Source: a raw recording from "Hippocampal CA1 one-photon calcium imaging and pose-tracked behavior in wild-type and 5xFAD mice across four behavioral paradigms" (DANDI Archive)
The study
A collection of one-photon miniscope recordings from dorsal hippocampal CA1 of freely moving wild-type and 5xFAD mice in open-field and contextual fear tasks, made for asking how CA1 cells represent place, movement, objects and context.

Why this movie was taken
One session of many, not chosen for its content. Wild-type male H09, 6 months, day 4 of 4 in a 44 x 44 cm arena with four fixed objects; no drug is listed. Neurons express GCaMP6s (AAV, CAG promoter; brighter when calcium rises), viewed through a GRIN lens. Left: fluorescence, fixed contrast. Right: local dF/F above each pixel's 30th percentile, diffuse background removed, black 0 to white +13.3%; field-wide changes show only on the left. The 59.43 s clip starts 247 s into the session; 178 frames, each averaging 10 (about 0.34 s), so fast events blur. Pixels 2.12 µm; each panel about 0.8 mm wide. The video was motion-corrected by the authors and lossily compressed; bleaching is uncorrected. The animal is not shown. Scored: at object 3 0.0-0.4, 4.0-5.8, 48.9-50.4 s; rearing 14.1-15.5, 57.3-58.1 s; corner 20.1-24.3, 27.1-28.9, 38.0-45.0, 56.8-59.4 s; 2 s mean speed 1-16 cm/s, highest 30-38 s, lowest 40-44 s.

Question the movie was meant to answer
Which CA1 cells change fluorescence, when, and does this relate to position, movement, rearing or objects?

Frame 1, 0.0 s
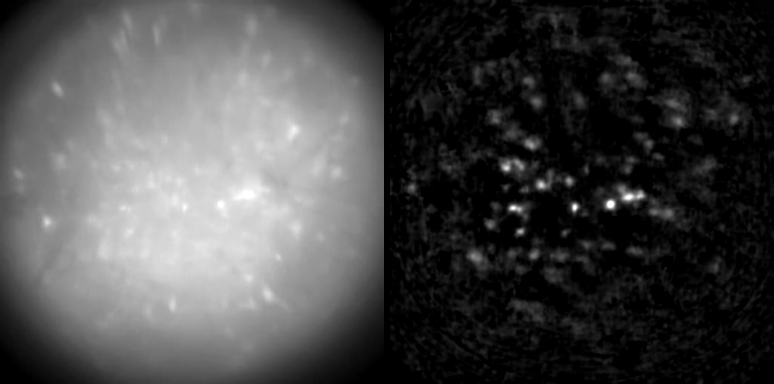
Dorsal CA1 is a thin sheet of densely packed pyramidal cells, with interneurons interspersed, driven by CA3 and entorhinal input. In other work, many pyramidal cells are nearly silent until the animal enters a particular part of an arena, their place field, where they fire in bursts. Spikes open voltage-gated calcium channels; GCaMP6s binds the incoming calcium and brightens, then fades over a second or more, so its signal is a slowed report of firing. CAG is not pyramidal-specific, so some labelled cells may be interneurons. The recording asks which cells become active as this mouse moves, rears, and visits corners and objects it may already know by day 4.

At this moment, scored as being at object 3, a sparse subset is above its own baseline. A compact, soma-sized spot and a neighbouring cluster near the field centre are strongest, with a few dozen weaker spots scattered around them, while most of the sheet stays dark in dF/F. The broad raw glow is probably mostly neuropil and out-of-focus cells. Some spots bright in raw fluorescence have little dF/F, so resting brightness alone does not show activity. One frame cannot tell when these cells fired or link them to the object, and uncorrected bleaching could inflate early dF/F.

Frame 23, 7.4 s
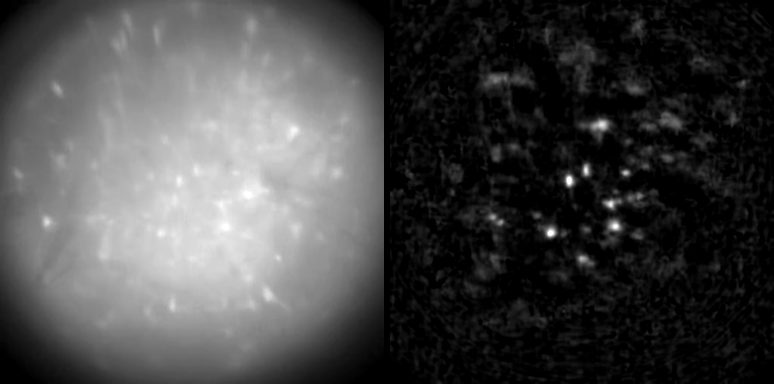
CA1 activity passes from one sparse group of cells to another over these seven seconds. Many of the scattered cells active at the start fade by 3.7 s, as expected when firing stops and GCaMP6s releases its calcium. During the second scored object 3 visit (4.0-5.8 s), a previously dark cell near the field centre is bright by 4.7-5.0 s and its close neighbour by 6.0 s, along with another cell farther off. By 7.4 s, after the visit, two more cells beyond the original cluster have become strong, while the central pair is still lit, through continued firing or slow decay.

The compact spot that led at 0.0 s dims and then recovers by 4.7-5.0 s, and the cluster beside it does the same, so both are bright on both visits. The compact cell also dims in raw fluorescence, so the dip is real, although sideways smearing around 3.7 s may exaggerate it. These are candidates for firing tied to object 3 or its surroundings. Most of the outlying early cells do not return, and the central pair was absent or weak on the first visit, so object 3 alone does not explain the pattern. Place fields crossed in sequence could produce this turnover, but heading, speed or chance firing could too.

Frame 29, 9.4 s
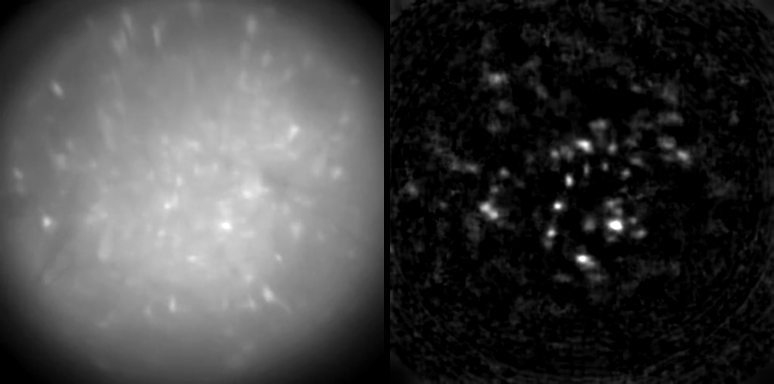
Activity keeps passing between CA1 cells, with new ones joining at different moments while earlier ones fade. One of the cells strong at 7.4 s climbs further, peaks around 8.1-8.4 s and stays bright, so it probably kept firing after its first rise. A cell between the central pair and another lit neighbour appears at 8.4 s and is bright by 8.7 s, as a cell at the cluster's edge also strengthens. By 9.4 s another cell beyond the pair has brightened within about one frame, along with a small group farther off.

The central pair and that lit neighbour dim gradually over the two seconds. Such fast rises and slow fades fit brief bursts followed by GCaMP6s decay, so the overlap need not mean that all these cells are firing together.

No object visit, rearing or corner is scored here, so none of these is needed for the turnover. Successive place fields remain plausible, but the mouse's path is not shown. Neighbouring cells rise at different times, in line with other work finding little place topography in CA1.

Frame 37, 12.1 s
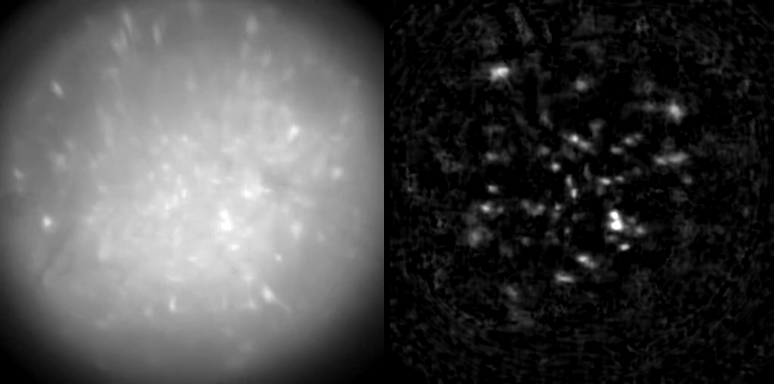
CA1 recruits another set of cells while the field as a whole grows more active. A cell touching the brightest one at 9.4 s switches on between 9.7 and 10.4 s, and both remain bright to 12.1 s. Lasting nearly two seconds, the second cell's signal could reflect repeated firing or slow GCaMP6s decay. From 11.1 s, more cells join around the centre and two broader spots rise well away from it. Their gradual rise suggests accumulating calcium from several bursts, and their breadth suggests cells slightly out of focus. The central pair meanwhile fades, continuing the turnover.

Raw fluorescence also brightens broadly, by about 8% from 11.1 to 12.1 s. This is probably shared neuropil and out-of-focus activity, perhaps from a stronger common input, though a small focus shift could contribute.

None of this coincides with a scored object visit, corner or rear, and the next rear begins two seconds later. Mean speed is somewhat higher than in the preceding two seconds (8 against 5 cm/s over 10-12 and 8-10 s), so a movement-related input is compatible with the broad rise, but the difference is small and location is not shown.

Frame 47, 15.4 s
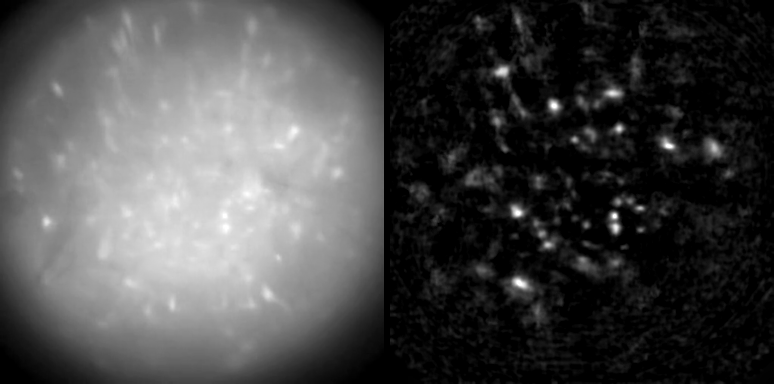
CA1 shifts to a largely different active set as the mouse rears (scored 14.1-15.5 s). A cell well above the central group is bright by 14.4 s, while another left of centre builds from 14.4 to 15.4 s. Within the last 0.6 s, four scattered cells become strong: one far below the centre that was dark at 14.8 s, one near the first recruit and two toward the right edge. Two of them also appear as new raw spots, supporting real calcium rises. Curved streaks in dF/F suggest slight tissue distortion, so fainter changes are less secure.

The touching pair dims unequally, the lower cell before the upper, so each is probably firing independently. Staying lit for over five seconds, they probably fired repeatedly. One distant broad spot peaks near 13.8 s and the other fades.

Rearing, or the place where it happens, could drive this recruitment, but turnover was already under way by 13.8 s and one rear cannot separate them. Broad raw fluorescence climbs about 6% from 13.4 s to a peak at 14.8 s and then eases by 15.4 s. Shared input may therefore have risen around the start of the rear, but the four late cells strengthen as the glow falls, so they do not simply follow it.

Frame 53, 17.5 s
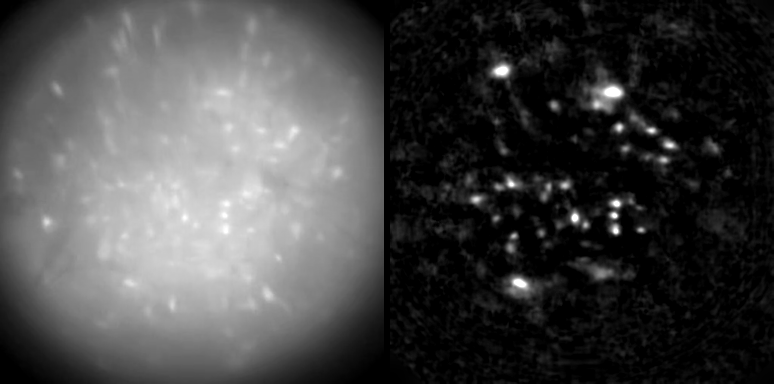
CA1 hands over again after the rear ends at 15.5 s, this time recruiting cells in two steps. A cell high in the field, already rising at 15.4 s, becomes one of the brightest by 16.1 s and stays lit, while several cells to its lower right join by 16.5 s. From 16.8 s, several cells left of centre appear, with a strong cell near the middle and, by 17.1 s, another just above the touching pair. Around 15.5-15.8 s the pair's lower cell gives way to a different cell about 10 µm beneath it, which stays bright to 17.5 s. This looks like a handover between close neighbours, not renewed firing of the same cell.

The rear-time cells diverge. The one left of centre and the one above the central group fade, but the cell far below stays bright, so continued firing or slow decay outlasts the rear.

No scored behaviour coincides with this turnover; new place fields remain possible. Many small raw spots also look crisper by 17.5 s, so a slight focus shift may contribute to the near-simultaneous weak signals, less plausibly to the strong, separately timed ones.

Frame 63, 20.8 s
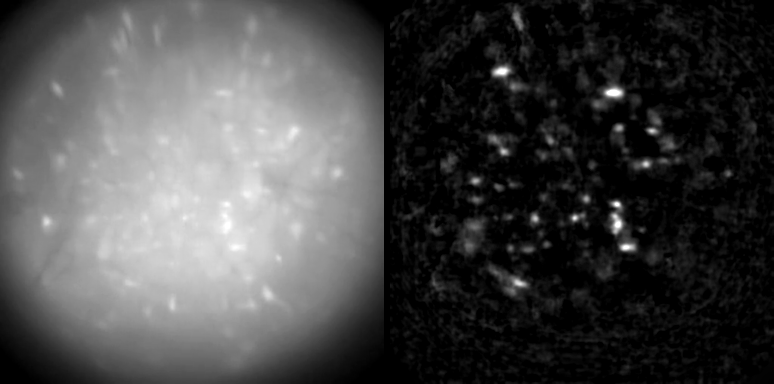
CA1 mostly winds down from its post-rear activity, then begins recruiting a new local group as the mouse reaches a corner (scored from 20.1 s). One cell left of centre switches on by 18.1 s and fades over the next two seconds. Most left and central cells also dim, as expected when GCaMP6s releases calcium after firing slows. Two cells high in the field stay strong throughout, so they probably keep firing.

A cell below and to the right of the touching pair is faint at 19.8 s, clear at 20.1 s and strong by 20.8 s. The cell directly beneath the pair fades to about half by 20.1 s, and then the original lower cell's site lights again within a frame, by 20.5 s. That is probably the same lower cell firing anew after several seconds of low signal, although an overlapping neighbour is possible. Both appear in raw fluorescence, supporting real calcium rises. A cell farther up and to the right also strengthens from 19.8 s.

Because this recruitment starts around or just before corner entry, it could reflect the approach, the place or chance. Broad raw fluorescence rises by about 12% from 18.5 to 21 s, so shared input probably increases too. Small raw spots lose some contrast by 20.1 s, so a slight focus shift may add to the shared dimming.

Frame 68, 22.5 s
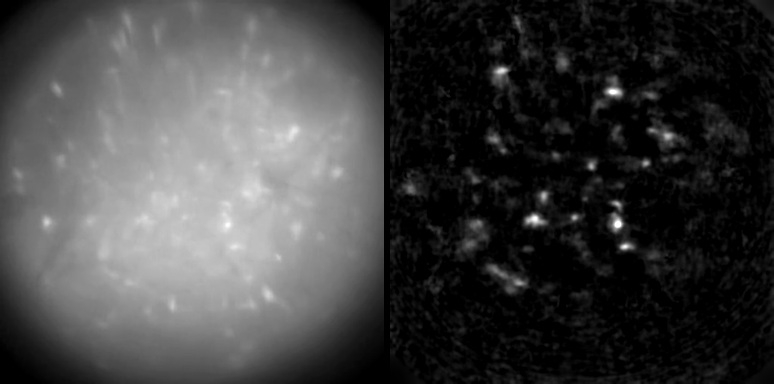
CA1 narrows its active set while the mouse stays in the corner, with a few cells joining as most of the earlier ones fade. A cell left of the touching pair strengthens from 21.5 s and broadens by 21.8 s, so an adjacent cell may have joined it. A neighbour just above appears at 22.2 s and is clearer by 22.5 s. Another cell, between these and the upper group, emerges at 22.2 s and persists. These staggered starts, more than a second after corner entry, argue against one shared response to arriving there. Small movements within the corner, head direction or chance firing could all contribute.

The touching pair diverges again: the lower cell stays strong, probably through continued firing, while the upper dims. The cell below them and the two high in the field fade gradually, as expected if firing slows and GCaMP6s releases calcium.

Broad raw fluorescence also falls, so shared neuropil activity is probably declining, although a focus shift remains possible.

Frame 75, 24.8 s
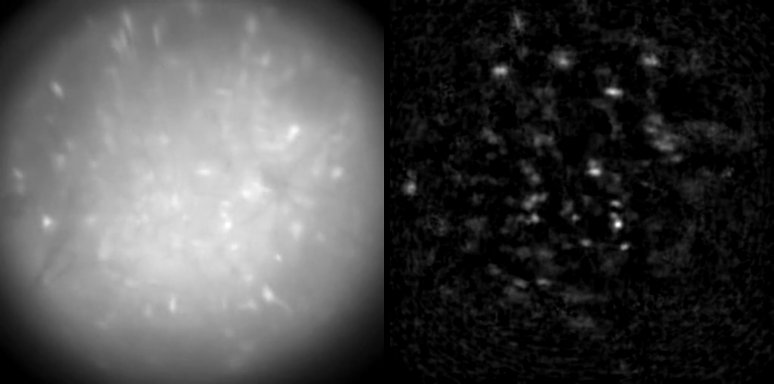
CA1's shared signal rises as the mouse reaches the end of its corner visit (24.3 s), while most cells already lit keep fading. Broad raw fluorescence brightens from about 23.5 s and is roughly 13% higher by 24.8 s, reversing the earlier decline. It begins just before the scored exit, as mean speed goes from 3 cm/s over 22-24 s to 12 cm/s over 24-26 s. Stronger input to many neuropil processes and out-of-focus cells as the mouse sets off is therefore plausible, and bright resting cells near the edge keep their contrast, which argues against a focus shift as the main cause.

The touching pair's lower cell, the cell below it, the group to its left and two long-lit cells high in the field all dim gradually, consistent with less firing and GCaMP6s decay. A few cells move the other way. Two more high in the field strengthen during the corner visit, one already visible before this interval and the other rising mainly between 23.5 and 23.8 s, so they do not share one start. After the exit, a cell near the centre switches on between 24.5 and 24.8 s, beside a weaker active one, and appears as a new raw spot. Its abrupt start suggests a fresh burst, perhaps a place field being entered.

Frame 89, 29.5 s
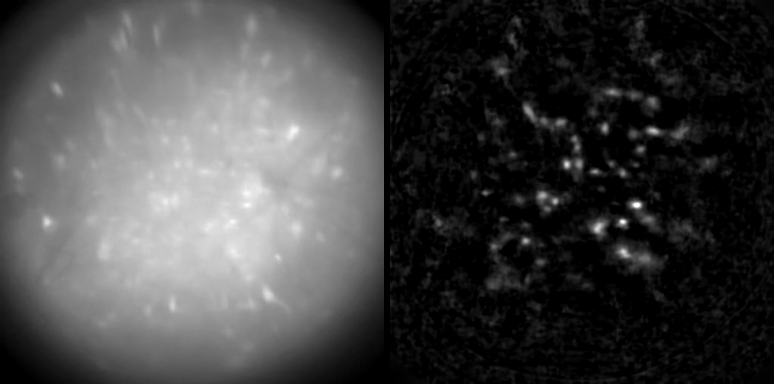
CA1 passes activity in two waves spanning the second corner visit (27.1-28.9 s). The near-centre cell that began before 24.8 s is stronger by 25.5 s, stays bright to 27.2 s, then fades. A neighbour to its right lights at 25.5-26.5 s, while an elongated cell up and to the left becomes strong by 26.5 s, before corner entry. The touching pair's lower cell nearly disappears by 27.2 s.

Between 27.9 and 28.5 s, two cells close to the pair's old site brighten sharply, and another below them strengthens. The nearer one lies about 10 µm from the former lower cell, so it is probably a different neighbour. By 29.5 s, after the exit, several cells left of these have joined.

This second wave starts inside the corner as the mouse slows (8 cm/s over 26-28 s, 3 cm/s over 28-30 s), so gathering speed does not explain it. Something about this part of the corner, or a change of heading, could, but corner occupancy alone does not. Broad raw fluorescence declines by about 7% from 27.2 to 29.5 s, consistent with weaker shared input as the mouse slows; the strongest newcomers stand out in raw fluorescence, supporting real calcium rises.

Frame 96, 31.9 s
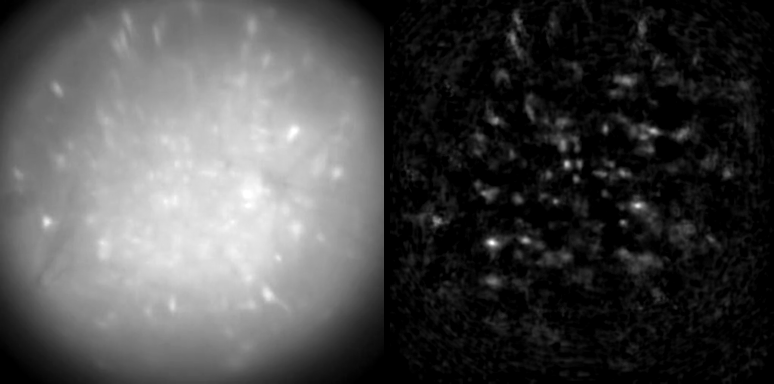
CA1 hands activity from the post-corner cells to a small group near the field's lower left as the mouse makes a fast run (mean 14 cm/s over 30-32 s). A cell there is faint at 29.9 s, clear by 30.2 s, becomes the strongest by 30.9 s and stays bright to 31.9 s, which suggests a burst followed by further firing or slow GCaMP6s decay. Its right-hand neighbour instead peaks around 30.2 s and dims, so the two are not firing in lockstep. Of the cells recruited around the second corner exit, the broad one left of the brightest pair has nearly gone by 30.9 s and others fade, while the uppermost stays lit.

Broad raw fluorescence rises by about 7% from 30.2 to 31.6 s, with the run. In other work, CA1 activity often increases with running speed, so stronger shared input to neuropil and out-of-focus cells is plausible. Bright resting cells near the edge keep their contrast as the glow rises, which argues against a focus shift as its main cause. The glow and the sparse set move in opposite directions here: the number of strongly lit cells falls while the shared signal climbs. New place fields crossed at speed could explain the newcomers.

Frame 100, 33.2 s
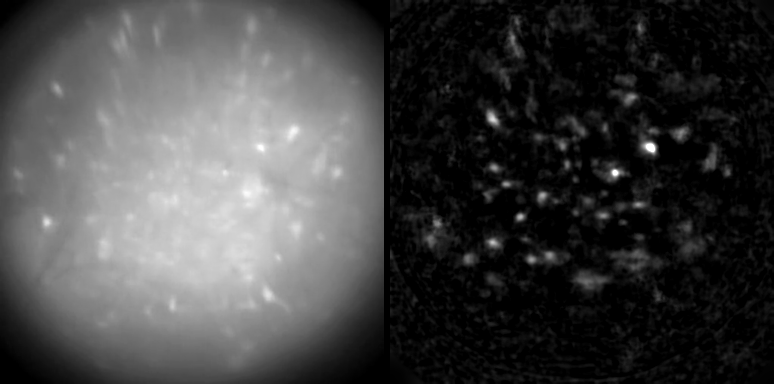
CA1 activity moves from the lower-left group to a new scattered set as the mouse pauses between fast runs (mean 2 cm/s over 32-34 s, after 14 cm/s). A cell right of and above the centre is visible by 32.2 s, very bright by 32.6 s and at the display ceiling by 32.9 s, so it is probably firing a strong burst. It sits where a cell was briefly bright during the second object 3 visit (4.4-6.0 s), so the same cell probably fires again. A cell nearer the centre climbs over the same second, and both stand out as new raw spots, supporting real calcium rises. One far to the upper left strengthens mainly between 32.6 and 32.9 s, and another left of centre appears only by 33.2 s. These staggered starts fit place fields crossed in sequence or a stop at a new place, but the path is not shown.

The lower-left cell dims slowly, consistent with reduced firing and GCaMP6s decay, while two cells to its lower right brighten by 32.6 s.

Broad raw fluorescence falls by about 9% between 31.9 and 33.2 s, as the mouse slows. This supports the suggestion that running raised it, and also shows that strong single-cell firing and the shared signal can move in opposite directions.

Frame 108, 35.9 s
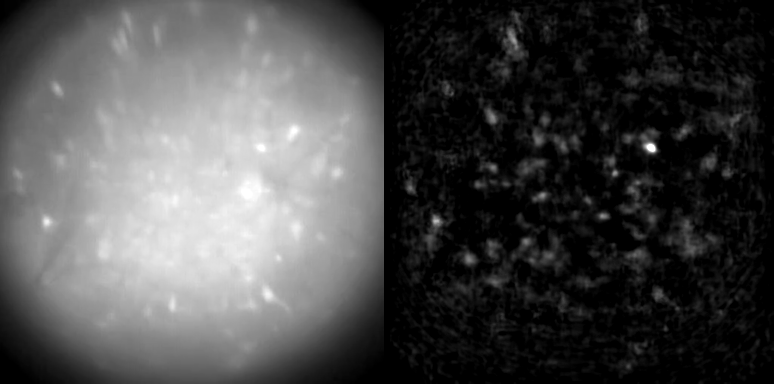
CA1 lets most of its sparse set fade over these seconds while one cell stays strongly active and the shared signal climbs. The cell right of and above the centre peaks near 33.9 s. It still fills the display range at 35.9 s, but its raw contrast over its surroundings has by then fallen by roughly 40% from the peak, so its first burst is decaying; further firing may slow the fall. The cell nearer the centre, which rose with it, dims steadily from 33.6 s, consistent with a shorter burst and GCaMP6s decay. Two cells, one below the centre and one to its left, strengthen until about 34.2-34.6 s, then fade, showing separate timing again.

Broad raw fluorescence rises by about 12% from 34.2 to 35.9 s, as the mouse runs again (16 cm/s over 34-36 s). It was high in the previous run, dipped in the pause at 32-34 s and now rises once more, so it tracks running twice over. Stronger neuropil and out-of-focus activity during locomotion is the likely reading, though running-related tissue or blood-volume changes could add to it. Bright resting cells keep their contrast, so a focus shift is not the main cause. As in the first run, the individual cells thin out while the glow climbs, and no strong new cell replaces those lost.

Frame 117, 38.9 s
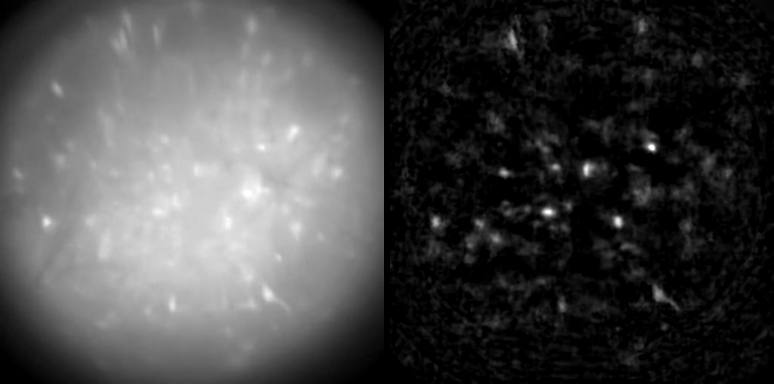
CA1 stays in its sparse state through the end of the fast run, then recruits a new set of cells within about 0.6 s, shortly after corner entry at 38.0 s. The cell right of and above the centre has stopped declining: its raw contrast holds nearly level from 36.3 to 38.9 s, which slow decay alone would not give, so renewed firing probably keeps its calcium up. A small central cell is clear by 37.6 s but has largely faded by 38.9 s, a briefer episode that starts before the corner. Near the lower right, a cell with a tapering process becomes clearer from 36.9 s, part of a slow rise in its brightness.

Between 38.3 and 38.9 s, three separated cells around the centre become strong and several weaker ones join, mostly to their left. The middle one sits within a few micrometres of a member of the central pair lit at 6 s, so it is probably the same cell firing again. Slowing, the corner or its approach could drive this near-synchronous recruitment; earlier corner visits did not show one consistent response. All three stand out as new raw spots, supporting real calcium rises.

Broad raw fluorescence stays at its highest level through the run (15 cm/s over 36-38 s) and drops by about 7% between 38.3 and 38.9 s as the mouse slows (5 cm/s over 38-40 s), again following movement.

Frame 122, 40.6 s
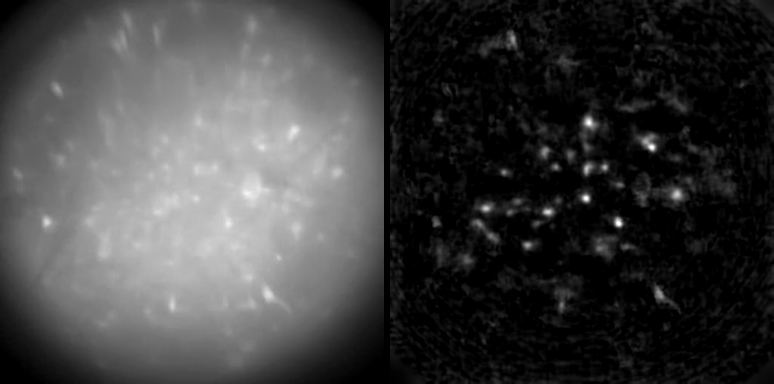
CA1 recruits a second set of cells while the mouse stays in the corner and enters its slowest period (40-44 s). Two previously dark cells, one above and one just below the central cell, appear together at 40.3 s and are strong by 40.6 s, both standing out as new raw spots, so fresh bursts are likely. A neighbour joins the long-lit cell right of and above the centre over the same frames, and one far to the left follows at 40.6 s. A cell to the right instead builds gradually from 39.3 s, suggesting accumulating calcium.

The central and left members of the earlier strong trio dim, consistent with reduced firing and GCaMP6s decay, while the third fades little.

Broad raw fluorescence falls, compatible with weaker shared input as the mouse slows, though a focus shift remains possible. In other work, sharp-wave ripples activate groups of CA1 cells during immobility; that could explain the paired onset, but 0.34 s averaging and the lack of electrical recording leave it untested.

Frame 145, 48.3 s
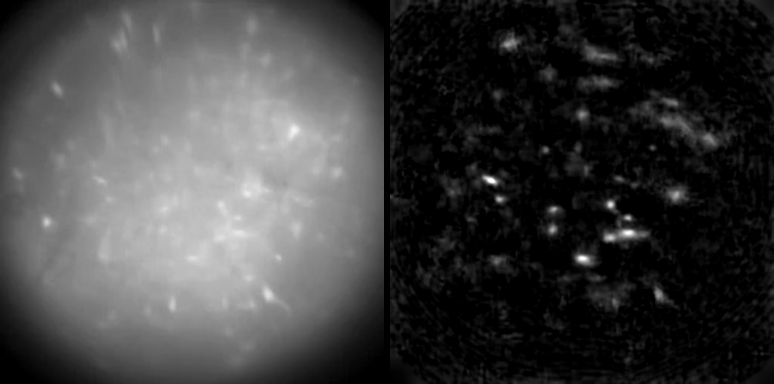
CA1 lets its corner-time set fade while the mouse is slow, then recruits a new group after it leaves the corner (45.0 s). The two cells that came on together at 40.3 s dim through 42.0-43.3 s, as do most others, consistent with less firing and GCaMP6s decay. At 42.0 s the brightest point of the curved central signal lies about 10 µm from the central cell lit at 38.9 s, so an overlapping neighbour is probably firing. The original central cell then brightens again and is the strongest at 44.3 s, before fading by 48.3 s. It therefore probably fires in two episodes within one corner visit, so occupancy alone does not set its firing. A cell to its right stays lit throughout, probably by repeated firing.

Cells to the left and lower right strengthen by 47.0 s. By 48.3 s one left cell, one below the centre and an elongated lower-right group are strong and visible in raw fluorescence, supporting real calcium rises. A compact cell lights abruptly by 48.0-48.3 s exactly where the one that led the first two object 3 visits lay, after more than 25 s of silence. This precedes the scored object 3 visit (48.9 s) by under a second, so approach or path could drive it. The cell below the centre also lies where one was lit at 8-12 s. Sideways stretching may broaden some spots.

Broad raw fluorescence reaches its minimum, near 150 against 190 in the fast run, while the mouse moves at 1-2 cm/s, and partly recovers by 47.0 s as it moves at 9 cm/s, compatible with movement-related shared input.

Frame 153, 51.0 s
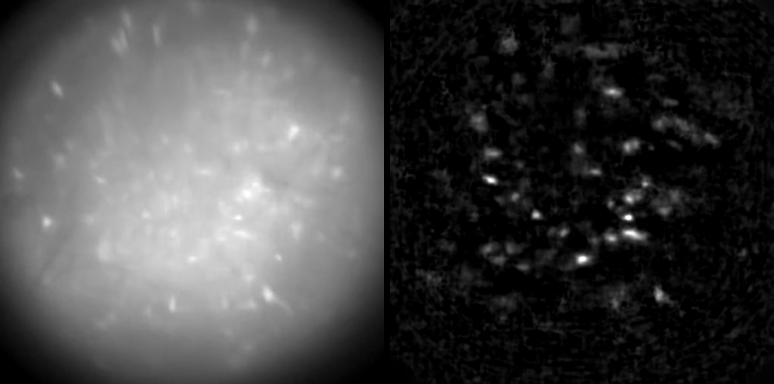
CA1 adds cells one after another through the scored object 3 visit (48.9-50.4 s), while most of the strong approach group stays lit. The cell below the centre, the left cell and the elongated lower-right group are bright before, during and after the visit. They probably keep firing, although GCaMP6s decay could hold up some of the signal, and their early start argues against arrival at the object as the trigger.

A compact cell just above the elongated group strengthens sharply at 48.7 s. The neighbour above it, emerging at 49.0-49.4 s and strongest about 50.4 s, lies within the cluster that was bright on the first two object 3 visits. The compact cell that led those visits is also lit again, fading from about 49 s. These two, about 40 µm apart, are thus active around all three visits and mostly quiet between, a possible object or place response. In other work, some CA1 cells have fields slightly before or at landmarks (PMC5321734). With so many cells, though, a pair of such matches could occur by chance.

Another cell farther up jumps at 49.7 s and peaks around 50.0 s. A cell high in the field and one left of centre build from about 50.0 s and are clear at 50.7 s, after the visit. Meanwhile a weaker pair left of centre fades. These staggered onsets show that small changes in position or heading matter as well. Broad raw fluorescence rises from 50.4 s to 51.0 s, as the mouse speeds up (11 cm/s over 50-52 s).

